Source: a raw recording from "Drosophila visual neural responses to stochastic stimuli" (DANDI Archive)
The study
The authors altered ion channel expression in single cell types of the fly motion-detection circuit and asked how the timing of excitatory and inhibitory inputs relates to the speed tuning of motion detection. Mi1 is an excitatory medulla input to the direction-selective T4 cells.

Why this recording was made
It is one of many from control and manipulated flies, collected to measure visual responses of individual cell types; nobody chose it for what it shows. A living female Drosophila carries RNAi against the sodium channel para in Mi1. Mi1 neurons in the optic lobe express GCaMP6f, brighter when calcium rises, imaged by two-photon microscopy (930 nm). One fluorescence panel, in grey. Visual stimuli were used in the session, but what was shown during this clip is not stored. Clip time 0-59.69 s, 195 frames, cut from mid-recording (raw frames 5069-5848 of 11577). Four raw frames are averaged per frame, about 0.31 s each, assuming 13 Hz (the series header says 3 Hz, taken to be an error). Light smoothing, fixed contrast, enlarged 2x; scale not recorded. Stored frames appear already motion-corrected, so black margins or jumps may occur; bleaching is uncorrected. Horizontal stripes or uniform flicker are probably stray stimulus light. Brightness cannot be compared between movies.

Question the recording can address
Does Mi1 fluorescence change during the clip, and if so where, when and how much?

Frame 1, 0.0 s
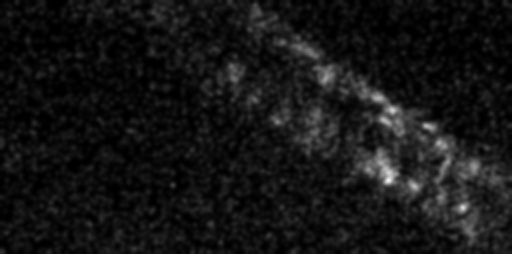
Mi1 neurons repeat once per visual column, each sending a single neurite down through the medulla that branches at set depths, known from other work as layers M1, M5 and M9-10. Light increments silence glutamate release from L1, which lifts inhibition through the GluClα chloride channel, though in other flies Mi1 keeps its ON responses when only its own GluClα is removed, and GABA acting on Rdl receptors also contributes (PMC6845231). Mi1 then depolarises, calcium enters through voltage-gated channels, and its terminals in M10 release acetylcholine onto T4 dendrites. Sodium current through Para could boost or sharpen these responses. The RNAi should reduce that current, although this clip alone cannot show its effect. What it can test is whether calcium changes, and whether the layers change together.

Mi1 arbors are visible here as two roughly parallel, beaded bands, one nearly continuous and one broken into clumps that may be the arbors of individual columns. They are probably two of these layers, or two tiers of one. A thin process running between them near the brighter end is probably a connecting neurite. Which band is M10 cannot be settled from this frame. The arbors stand out from a dim, noisy background, but unevenly. Expression, focal depth or resting calcium could each explain the brighter patches, so this frame sets a baseline and does not show that any cell is responding.

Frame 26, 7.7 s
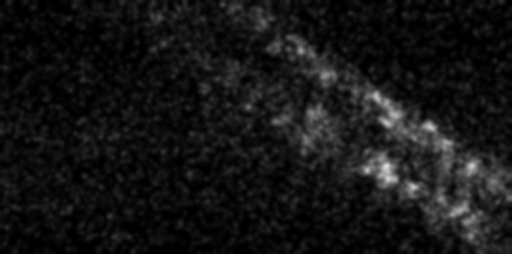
Mi1 calcium most likely rises and falls repeatedly over this interval, with facing parts of the two bands moving together. The arbors jump to a high by 0.3 s, settle by 1.2 s, and fall by 2.5 s. A smaller rise at 2.8-3.1 s is confined to the mid-band and faint end while the bright end stays low. All are dim at 3.7-4.0 s, raised from 4.3 to 5.5 s, dim at 6.5 s and bright again at 7.1 s. The surrounding tissue stays about equally dark, so stray light cannot explain the arbors' gains. The same patches return in place, so the arbors are being modulated rather than replaced by others sliding into view, although small focal shifts could also dim both bands together.

Depolarisation spreading along each neurite would couple the bands in this way. The columns are less uniform: at 5.2 s the faint-end arbors are well above their usual level while the bright end is not, and by 7.7 s this is reversed. Mi1 columns view different points in space, so a patterned stimulus could probably cause this. Without the stimulus record, neither ON responses nor any effect of para knockdown can be assigned.

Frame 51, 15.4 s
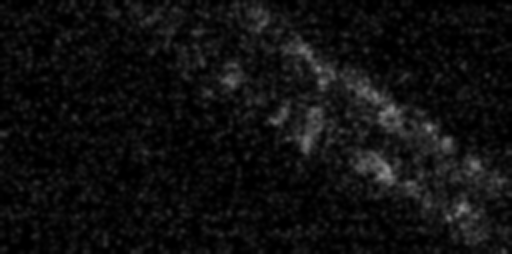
Mi1 neurons probably go through a bright-end high and then a faint-end one, with faster calcium swings on top. From 8.6 to 11.4 s the bright-end arbors of both bands stay mostly raised and peak at 9.8 s, then dim by 11.7 s. At 13.5 and again at 14.5 s the faint-end arbors rise to between about 1.6 and twice their average, while those at the extreme bright end stay below theirs. Everything has fallen by 14.8 s and is still low at 15.4 s. The last fall roughly halves the signal within a third of a second, so the neurons need only have lost depolarising drive or come under renewed inhibition, with calcium extrusion and GCaMP6f's sub-second decay setting the speed.

The columns therefore do not follow one shared course, but facing positions in the two bands agree closely, as expected if each position holds arbors of the same cells. Columns viewing different points in space could peak at different times. One mid-band arbor alternates between a diffuse patch and a sharp, elongated one, so small focal shifts probably contribute too.

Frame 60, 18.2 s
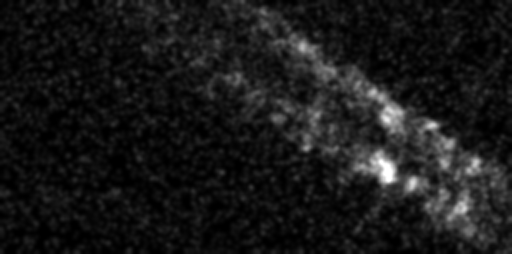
Mi1 neurons probably go through a weak calcium rise around 16.0-16.6 s, a low at 17.2 s, a brief moderate rise at 17.5 s, and, after another dip at 17.8 s, a strong rise within about a third of a second at 18.2 s. Voltage-gated calcium entry and GCaMP6f are fast enough for this, and the surrounding tissue stays far darker than the arbors, which argues against stray light.

The columns differ in timing and size. Faint-end arbors take part at 16.0-16.3 s but are fading by 16.6 s, when arbors toward the other end are still holding. At 17.8 s a cluster in each band, roughly opposite one another, stays brighter than its neighbours, and both become very bright at 18.2 s. They may belong to the same columns, coupled by their neurites, though no connection is visible here. The cluster in the clumped band, so dim at 15.4 s, returns in place, favouring a calcium change over lasting loss of focus. A moving or patterned stimulus could stagger columns, but brief focal shifts could also contribute.

At 18.2 s a faint thin process leaves that cluster on the side away from the other band, probably a neurite joining it to another part of the medulla.

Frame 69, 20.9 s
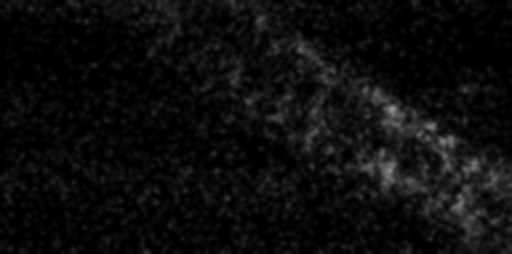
Mi1 neurons probably finish the strong calcium rise and then go through a second, somewhat smaller one. Both bands peak at 18.5 s, when arbors toward the faint end have joined in. They fall steeply by 18.8 s, stay fairly low through 19.7 s, climb through 20.0 s to another high at 20.3 s and are dim again by 20.9 s. The facing clusters rise and fall together, as expected if depolarisation spreads through each neurite, and the tissue outside the bands does not brighten enough to explain it.

Highs at 17.5, 18.5 and 20.3 s are unevenly spaced, so they do not suggest a fixed fast rhythm. Irregular, flickering visual input could produce such swings, as could brief movements of the brain.

Focus remains a rival: a small bead of the clumped band is compact at both highs but diffuse at 20.0 s, and an oblique process sharpens at 20.3 s, so movement may exaggerate the calcium swings.

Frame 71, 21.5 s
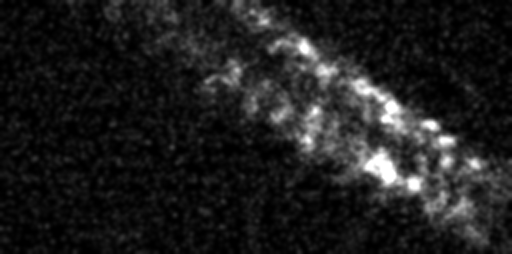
Mi1 neurons probably enter a very strong calcium rise, with both bands climbing together from the low at 20.9 s through 21.2 s to a bright state at 21.5 s, about three times the starting signal. Two successive gains within about 0.6 s fit renewed depolarisation opening voltage-gated calcium channels, with GCaMP6f adding some delay. The facing clusters lead at 21.2 s, when the faint-end arbors have gained much less; by 21.5 s those have more than doubled and nearly caught up relative to their usual level. The clusters also started brighter, but relative to each position's own average they are still ahead at 21.2 s, so their columns may respond slightly earlier.

Faint stripes cross the tissue outside the bands at 21.2 s, probably stray stimulus light, but they are far too weak to explain the arbors' gain and do not reveal which stimulus was shown. Some arbors also turn from diffuse patches into compact spots, so a focal shift may add to the rise.

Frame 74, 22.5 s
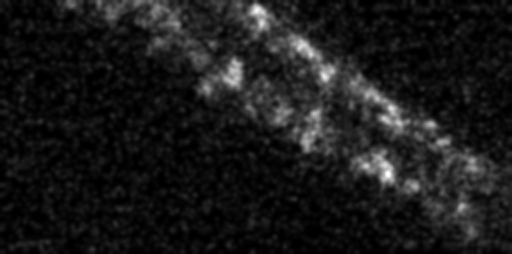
Mi1 neurons probably pass a calcium peak along the row of columns, bright end first. The facing clusters stay very bright from 21.5 to 21.8 s, then lose over 40 percent of their signal by 22.5 s, a fall that fits waning calcium entry, extrusion and GCaMP6f decay. The faint-end arbors rise from about twice to nearly three times their usual level between 21.5 and 21.8 s in the clumped band, and hold that level through 22.5 s. The continuous band shows the same split at the same positions: its bright-end arbors fade while its faint-end arbors are still at about two and a half times their average.

Opposite trends within one frame cannot come from a uniform change in excitation or stray light. The agreement between bands suggests that columns peak at different times, as a moving or patterned stimulus could produce. A tilt of the tissue through focus remains a rival, because it too would affect both bands at the same position, and the bright-end beads become more diffuse as they dim.

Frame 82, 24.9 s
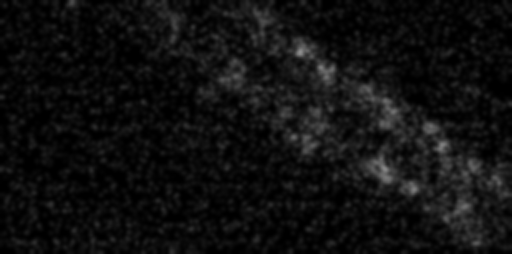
Mi1 neurons most likely leave the run of strong calcium rises unevenly, bright end first. By 22.8 s the bright-end arbors and facing clusters are below their average in both bands, as expected if depolarising drive weakens and extrusion lowers calcium, whereas the faint-end arbors are still at about one and a half times theirs. Signal then fluctuates, with a dip at 23.7 s and a modest rise at 24.3 s, before both bands are dim at 24.9 s. Such brief, small swings may be weak responses or movement.

The faint-end arbors take part in the 24.3 s rise more strongly than the facing clusters, relative to their own averages. Their calcium therefore outlasts that of the bright end by a second or more, which supports a real difference in the timing of columns, as unequal visual input could cause.

Focus still contributes: a thin process between the bands near the bright end, probably a connecting neurite, stands out at 23.4 s and is lost by 23.7 s. The low state alone cannot distinguish a weaker stimulus from renewed inhibition, or reveal an effect of para knockdown.

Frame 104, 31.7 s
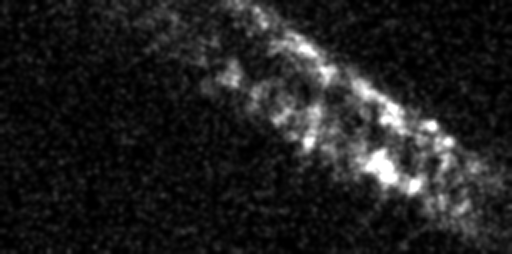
Mi1 neurons probably go through a run of moderate, rapid calcium swings and then a much stronger rise. Both bands reach moderate highs at 27.4, 28.3, 28.9, 29.8 and 30.5 s, with lows between them at 28.0 and 29.5 s. They fall again by 31.1 s and then nearly triple in about 0.6 s to very high signal at 31.7 s. Renewed depolarisation opening calcium channels could drive this. Stray light lifts the surrounding tissue slightly at times, but far less than the arbors gain, so it cannot explain these highs. The moderate swings are shared along the whole band, so they could follow flickering input to all columns, or partly reflect movement.

Columns again differ: from 30.5 to 31.7 s most arbors gain, including the faint-end ones, while those at the extreme bright end barely change. Unequal visual input or tilt through focus could do this.

At 27.1 s a thin, nearly continuous process spans the bands mid-way along, probably a connecting neurite. Its part in the clumped band brightens with both bands at 31.7 s, which supports coupling within a cell.

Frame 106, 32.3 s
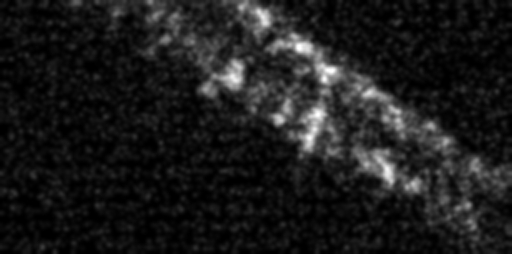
Mi1 neurons probably pass a calcium peak from column to column, from the bright end toward the faint end, within about 0.6 s. The facing clusters are highest at 31.7 s and have lost nearly half their signal by 32.3 s. The mid-band cell peaks at 32.0 s at almost three times its average, while the faint-end arbors of the clumped band are strongest at 32.3 s, at more than three times theirs. The continuous band follows the same order at the same positions, and stray-light stripes at 32.3 s are too faint to explain any of this.

A bright edge or pattern crossing the eye could depolarise neighbouring columns in turn; from other work, T4 cells compare such staggered inputs. The same order appeared at 21.5-22.5 s, about ten seconds earlier. That repeat favours a recurring visual input over chance, although tissue tilting through focus could mimic a wave.

At 32.0 s the mid-band neurite joins bright arbors in both bands, strengthening the case for coupling within one cell.

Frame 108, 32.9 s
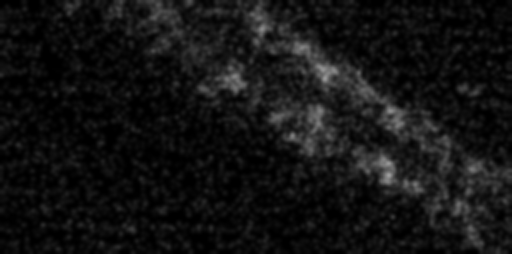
Mi1 neurons probably complete the calcium wave, with the columns that peaked last now falling the most. The mid-band arbors of the clumped band and the faint-end arbors of both bands dim modestly by 32.6 s, then steeply in both bands by 32.9 s. The facing clusters near the bright end, already well down from their peak, change less. Waning depolarisation, calcium extrusion and GCaMP6f decay could produce this fall within about 0.6 s. The later decline of later-peaking columns fits the proposed passage of activity across columns, but does not identify the stimulus.

The bands are not perfectly matched: at 32.6 s the clumped band's mid-band arbors have lost about a quarter of their signal, while those opposite have lost less than a tenth. Local differences in calcium entry or clearance could separate them, so coupling within a cell need not mean identical calcium. Arbors also change shape and become diffuse by 32.9 s, however, so a focal shift may exaggerate the fall and explain this brief mismatch.

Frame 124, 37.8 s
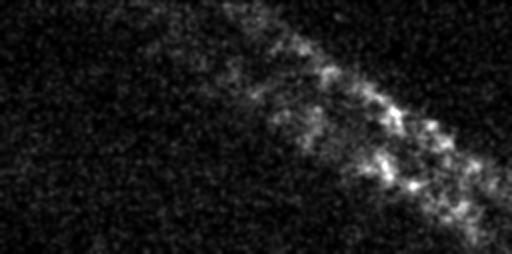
Mi1 neurons toward the faint end probably respond again while the bright end sinks, before the bright end takes over. Both bands recover slightly at 33.8 s, and from 34.5 to 34.8 s the faint-end arbors climb to about twice their average in both bands, with the facing clusters still a little below theirs. All then decline through 35.4 s to a low at 36.0 s and stay low to 36.9 s. The facing clusters sink from 34.5 to 36.0 s, longer than GCaMP6f's decay, so depolarising drive probably wanes gradually or inhibition builds up, with faster swings on top.

By 37.5 s both bands jump, and at 37.8 s the facing clusters and their bright-end neighbours are high, while the tissue outside stays far darker. The faint-end arbors join briefly at 37.5 s in the clumped band and are fading by 37.8 s. Columns at the two ends thus favour different moments, as unequal visual input could cause.

Focus could explain part of this contrast: a small bead of the clumped band stays compact even at the low, arguing against wholesale defocus there, but the faint-end arbor's shape is replaced by a different patch.

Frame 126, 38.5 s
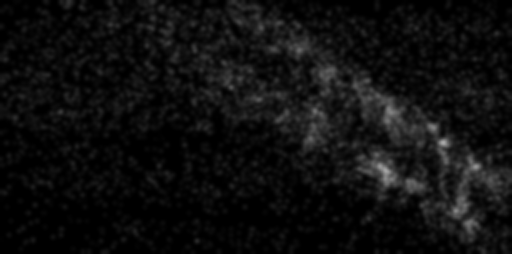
Mi1 neurons toward the bright end probably lose most of the calcium gained by 37.8 s. Both bands dim at 38.2 s and again at 38.5 s, and the clumped band's facing cluster holds on longer than its partner in the continuous band before it too fades. Weakening depolarisation, extrusion and GCaMP6f decay could produce this in about 0.7 s. The faint-end arbors show no clear later rise, so this response does not yet repeat the wave seen at 31.7-32.3 s; it may have stayed local to some columns, as unequal visual input could cause.

Focus shifts as well. A mid-band neurite links the bands at 38.2 s and is lost by 38.5 s, when two thin, roughly parallel processes stand out near the bright end while the arbors around them dim. Calcium loss alone would not reveal them, so movement probably exaggerates the fall. These processes look like neurites of separate columns, giving further anatomical support for coupling between bands, though not evidence that calcium travels along them.

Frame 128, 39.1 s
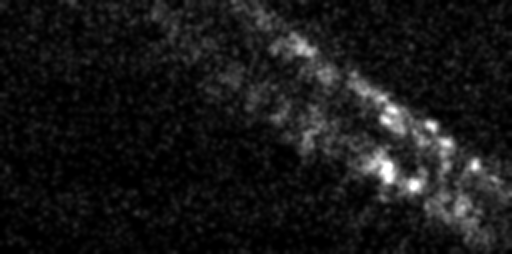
Mi1 neurons probably enter another strong calcium rise, about 1.3 s after the high at 37.8 s. The facing clusters are nearly unchanged from 38.5 to 38.8 s, while the faint-end arbors sink almost to nothing. Arbors all along both bands then rise within about a third of a second, fast enough for renewed depolarisation opening voltage-gated calcium channels. The tissue outside the bands does not brighten with them, which argues against stray light.

The rise is shared but uneven. The facing clusters and the clumped band's mid-band gain by a similar factor, a little under two, and the continuous band's mid-band by somewhat more. The faint-end arbors rise from near extinction only to about their usual level, so the bright end still dominates what is seen. A common drive to most columns, with weaker input at the faint end, could explain this.

Focus is a rival here: diffuse arbors resolve into compact beads at 39.1 s, while one of the two neurites seen at 38.5 s fades. Movement may therefore exaggerate this rise, as it may have the preceding fall.

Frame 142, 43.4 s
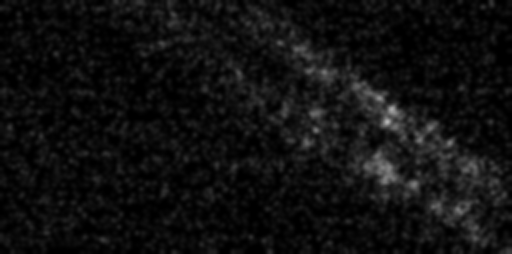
Mi1 neurons probably fire off two strong calcium rises in quick succession and then settle to low calcium. After dipping from 39.1 to 39.4 s, both bands climb to a high at 40.0 s, nearly twice their average, lose about half of it by 40.6 s, rise almost as high again by 41.2 s and fall by nearly half within a third of a second at 41.5 s. Such fast falls suggest that drive ends abruptly and extrusion clears the calcium. Both bands then stay low through 43.4 s, apart from slight recoveries at 42.5-43.1 s.

At both 40.0 and 41.2 s the mid-band and faint-end arbors gain along with the facing clusters, unlike at 39.1 s, so columns that were weak then can still respond. At 40.3 s the faint-end arbors hold more of their signal than the bright end does, a brief hint of the earlier order, but at 41.2 s no stagger is resolved.

The largest responses, near 21.8, 32.0 and now 40.0-41.2 s, recur roughly every ten seconds or slightly less, as a repeated stimulus could produce. The facing clusters keep their positions and much of their outline while dimming, favouring calcium change, although blurring of beads means focus may contribute.

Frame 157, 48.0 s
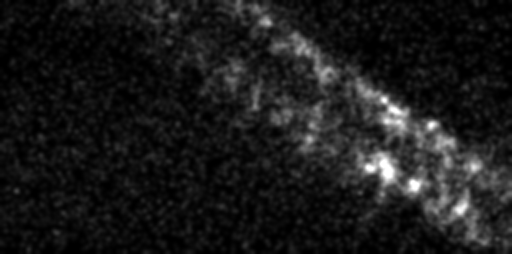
Mi1 neurons probably stay at low calcium for several seconds, with brief modest rises, then respond strongly together. Both bands are still dim at 44.3 s, brighten moderately at 44.6-44.9 s, fade by 45.2 s, rise for a single frame at 46.2 s, are dim again at 46.5 s, recover somewhat at 47.1 s and climb from 47.4 s through 47.7 s to a high at 48.0 s. Renewed depolarisation opening voltage-gated calcium channels could produce that last gain within about 0.6 s. The tissue outside the bands does not brighten nearly enough to explain it. The long quiet period suggests weak drive or sustained inhibition rather than exhausted cells, since the strong response returns.

The gain is largest in the facing clusters and bright-end arbors, which reach about one and a half times their average or more, while the faint-end arbors reach only slightly above theirs. Columns again differ; no order of peaking is resolved. The clumped band's facing cluster keeps its place and elongated outline from 46.5 to 48.0 s while brightening, which favours calcium over focus there. Elsewhere, thin processes between the bands come and go, and beads sharpen, so focus may still add to the rise.

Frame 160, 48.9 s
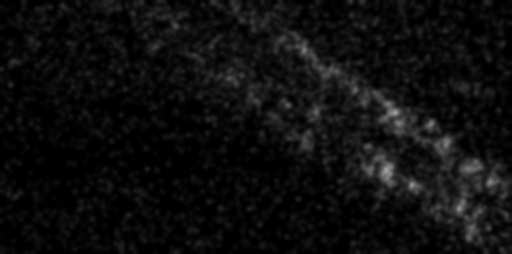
Mi1 neurons most likely lose the calcium gained at 48.0 s, returning to a low state within about 0.9 s. The facing clusters and other bright-end arbors drop most between 48.0 and 48.3 s, largely hold through 48.6 s, then dim again in both bands by 48.9 s. Weakening depolarisation, extrusion and GCaMP6f decay could produce this, and the pause suggests that some drive briefly persists. A faint haze over the surrounding tissue also fades, but it is too weak to account for the loss.

One arbor of the continuous band, beyond the middle toward the faint end, gains slightly at 48.3 s as the bright end falls. The faint-end arbors of the clumped band show no clear later peak, however, so this is not convincing evidence for another wave.

Focus shifts reshape the beads at 48.3 and 48.6 s. Yet by 48.9 s the clumped band's facing cluster and its neighbouring bead regain nearly their 48.0 s layout while far dimmer, which favours a real calcium fall.

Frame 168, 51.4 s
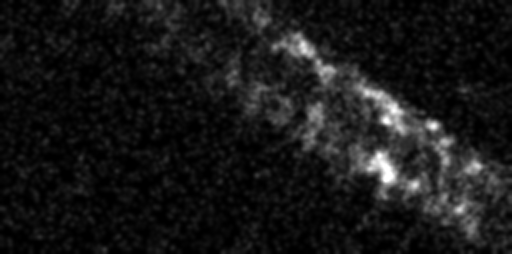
Mi1 neurons probably pass through a modest, unsteady calcium rise, fall back, and then respond strongly in both bands. The arbors are still dim at 49.2 s, nearly double by 49.5 s, ease through 50.2 s, recover at 50.5 s, are dim again at 50.8-51.1 s, and jump within about a third of a second to 51.4 s. Renewed depolarisation opening voltage-gated calcium channels is fast enough for this, and the tissue outside the bands does not brighten with the arbors, so stray light cannot explain the jump.

The jump is largest in the facing clusters and in the continuous band's mid-band. The clumped band's mid-band and the faint-end arbors gain less, and those at the extreme bright end do not gain clearly. Unequal visual input could favour the central columns, but no order of peaking is resolved.

The clumped band's facing cluster has nearly the same hooked outline at 50.5 s and, much brighter, at 51.4 s, which favours a calcium difference between those moments. It is more diffuse at 51.1 s, however, so a focal shift may deepen that dip and sharpen the final jump.

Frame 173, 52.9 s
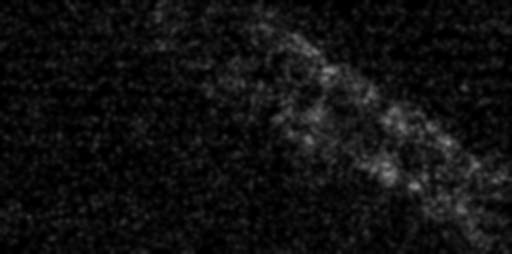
Mi1 neurons probably pass through a calcium peak that is staggered across columns, then fall to a low state. After a brief dip at 51.7 s, the facing clusters rebound at 52.0 s, but arbors at the extreme bright end never regain their 51.4 s level. Mid-band and faint-end arbors instead become strongest at 52.0-52.3 s, at about one and a half times their average or more, while by 52.3 s the facing clusters are already fading. Both bands then decline stepwise through 52.6 to 52.9 s, as waning depolarisation, extrusion and GCaMP6f decay could produce.

This order resembles the bright-to-faint-end sequences at 21.5-22.5 and 31.7-32.3 s, though the response is weaker, and fits a pattern crossing neighbouring columns' receptive fields. It comes again about ten seconds after the highs at 40.0-41.2 s, as a repeating stimulus could produce. Faint stray-light stripes at 52.9 s cannot explain a loss of signal.

The one-frame dip is less secure: the continuous band's facing cluster looks ring-like at 51.7 s and elongated at 52.0 s, so focus probably contributes, and tilt could also mimic some of the stagger.

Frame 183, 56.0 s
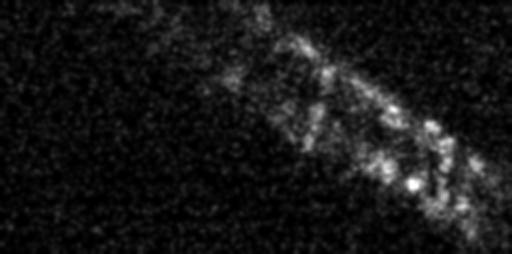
Mi1 neurons probably go through two modest calcium rises and then a stronger one. Both bands brighten by 53.2 s, fade to a low at 54.2 s, rise again by 54.5 s, and sink through 55.1 s to one of the lowest states of the clip at 55.7 s. They then more than double within about a third of a second, to 56.0 s. Renewed depolarisation opening voltage-gated channels could produce that gain, and the tissue outside stays dark.

The first two rises favour different arbors: the facing clusters are strongest at 53.2 s, but beads just beyond them toward the bright end dominate at 54.5 s, when the facing clusters stay below their average. Columns may therefore receive different input each time. By 56.0 s these beads gain most, more than threefold in the clumped band, and the facing clusters and faint-end arbors at least double.

At 56.0 s a beaded process spans the bands near the bright end, probably a neurite linking arbors that brighten together. Part of it, next to the continuous band, was already visible at 54.5 s. Beads sharpen as it appears, so focus may exaggerate the rise.

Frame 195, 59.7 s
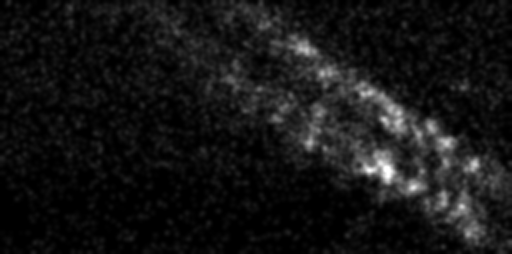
Mi1 neurons most likely lose the strong calcium rise quickly, stay low for about a second, and then respond twice more. Both bands collapse between 56.0 and 56.6 s, consistent with depolarising drive ending and extrusion clearing calcium. They remain low through 57.8 s, double within a third of a second to a high at 58.2 s, and fall back by 58.5 s. From a low at 58.8 s they climb over about a second to another high at 59.7 s. The first rise is as abrupt as earlier ones; the second is slower, so drive may build up progressively. The surrounding tissue stays dark.

At 58.2 s the beads toward the bright end gain most, and the faint-end arbors rise only to about their average. In the second rise, a bright-end bead of the continuous band is strongest at 59.1 s and dims by 59.7 s, while mid-band arbors gain, but the clip ends before any faint-end peak.

The clumped band's facing cluster has a similar two-lobed outline at 57.8 and 59.7 s while brightening greatly, favouring calcium there; its neighbouring bead changes shape, so focus may still contribute. Mi1 activity thus persists to the end, but without the stimulus record or a control, neither its cause nor any effect of para knockdown can be assigned.

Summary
Mi1 neurons repeat once per visual column. From other work, light increments relieve them of inhibition, partly glutamatergic from L1 and partly GABAergic (PMC6845231), and their calcium-triggered acetylcholine release excites T4. Here, arbors in two bands probably raise and lower calcium repeatedly. The largest highs are near 21.8, 32.0, 40.0 and 41.2 s, with others near 0.3, 9.8, 18.5, 48.0, 51.4-52.0, 56.0, 58.2 and 59.7 s; the deepest lows are near 17.2, 36.0 and 55.7 s. Many rises and falls take about 0.3-0.6 s, as voltage-gated calcium entry and GCaMP6f allow. Facing positions in the two bands change together almost perfectly (correlation about 0.9-0.98), and occasional neurites span the bands, which supports coupling within cells. Columns far apart agree much less (0.2-0.5). Beneath the fast, irregular swings lies a slow cycle of about ten seconds, and it reaches the bright end about three seconds before the faint end. The stimulus is unknown. Which band is M10 is not established, but thin processes leave only the clumped band on its outer side, so the continuous band is the likelier terminal layer.

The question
Yes for where, when and relative size. Signal in the bands, above the dark surroundings, ranges from about half to twice its clip average, while the surrounding tissue changes far too little to explain this; the last third is only about 7 percent dimmer than the first two, so bleaching is small. The facing clusters reach about twice their average at 21.8, 31.7 and 40.0 s. Faint-end arbors swing most in relative terms, to about three times their average at 21.8-22.5 and 32.3 s, and rise alone at 14.5 and 34.8 s. Calcium is the likeliest main cause, because distant columns rise at different times. Bead cores do not systematically sharpen against their surroundings as the bands brighten, but the fast swings shared by the whole field could still include movement. These are not ΔF/F values, since no resting baseline is known. A ten-second cycle also appears, more strongly, in one of two control flies and in another para-knockdown fly, so knockdown is unlikely to create it, and a repeated stimulus probably does. Without stimulus timing, neither visual responses nor any para knockdown effect can be assigned.

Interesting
Columns peak in sequence, bright end before faint end, at 21.5-22.5 and 31.7-32.3 s and more weakly at 51.4-52.3 s, in both bands. A pattern crossing neighbouring receptive fields could cause this. I am fairly confident of the stagger, less of its cause. Stimulus-aligned volumetric imaging, reversing the motion direction, should reverse a visual wave but not tissue tilt.

The ten-second cycle explains only about a tenth to two fifths of each position's variance. Slow changes in light or motion could set it, with flicker adding the fast swings; adaptation or brain movement could also shape it. My confidence is moderate, and the period depends on the assumed imaging rate. Recording the stimulus clock, and repeating the clip in darkness, would separate these.

The bands may briefly part: at 32.6 s mid-band arbors lose about a quarter of their signal in one and under a tenth in the other. Local calcium entry or clearance could differ between arbors of one cell. My confidence is low because focus shifted; sparse labelling with a calcium-insensitive red marker would test it.

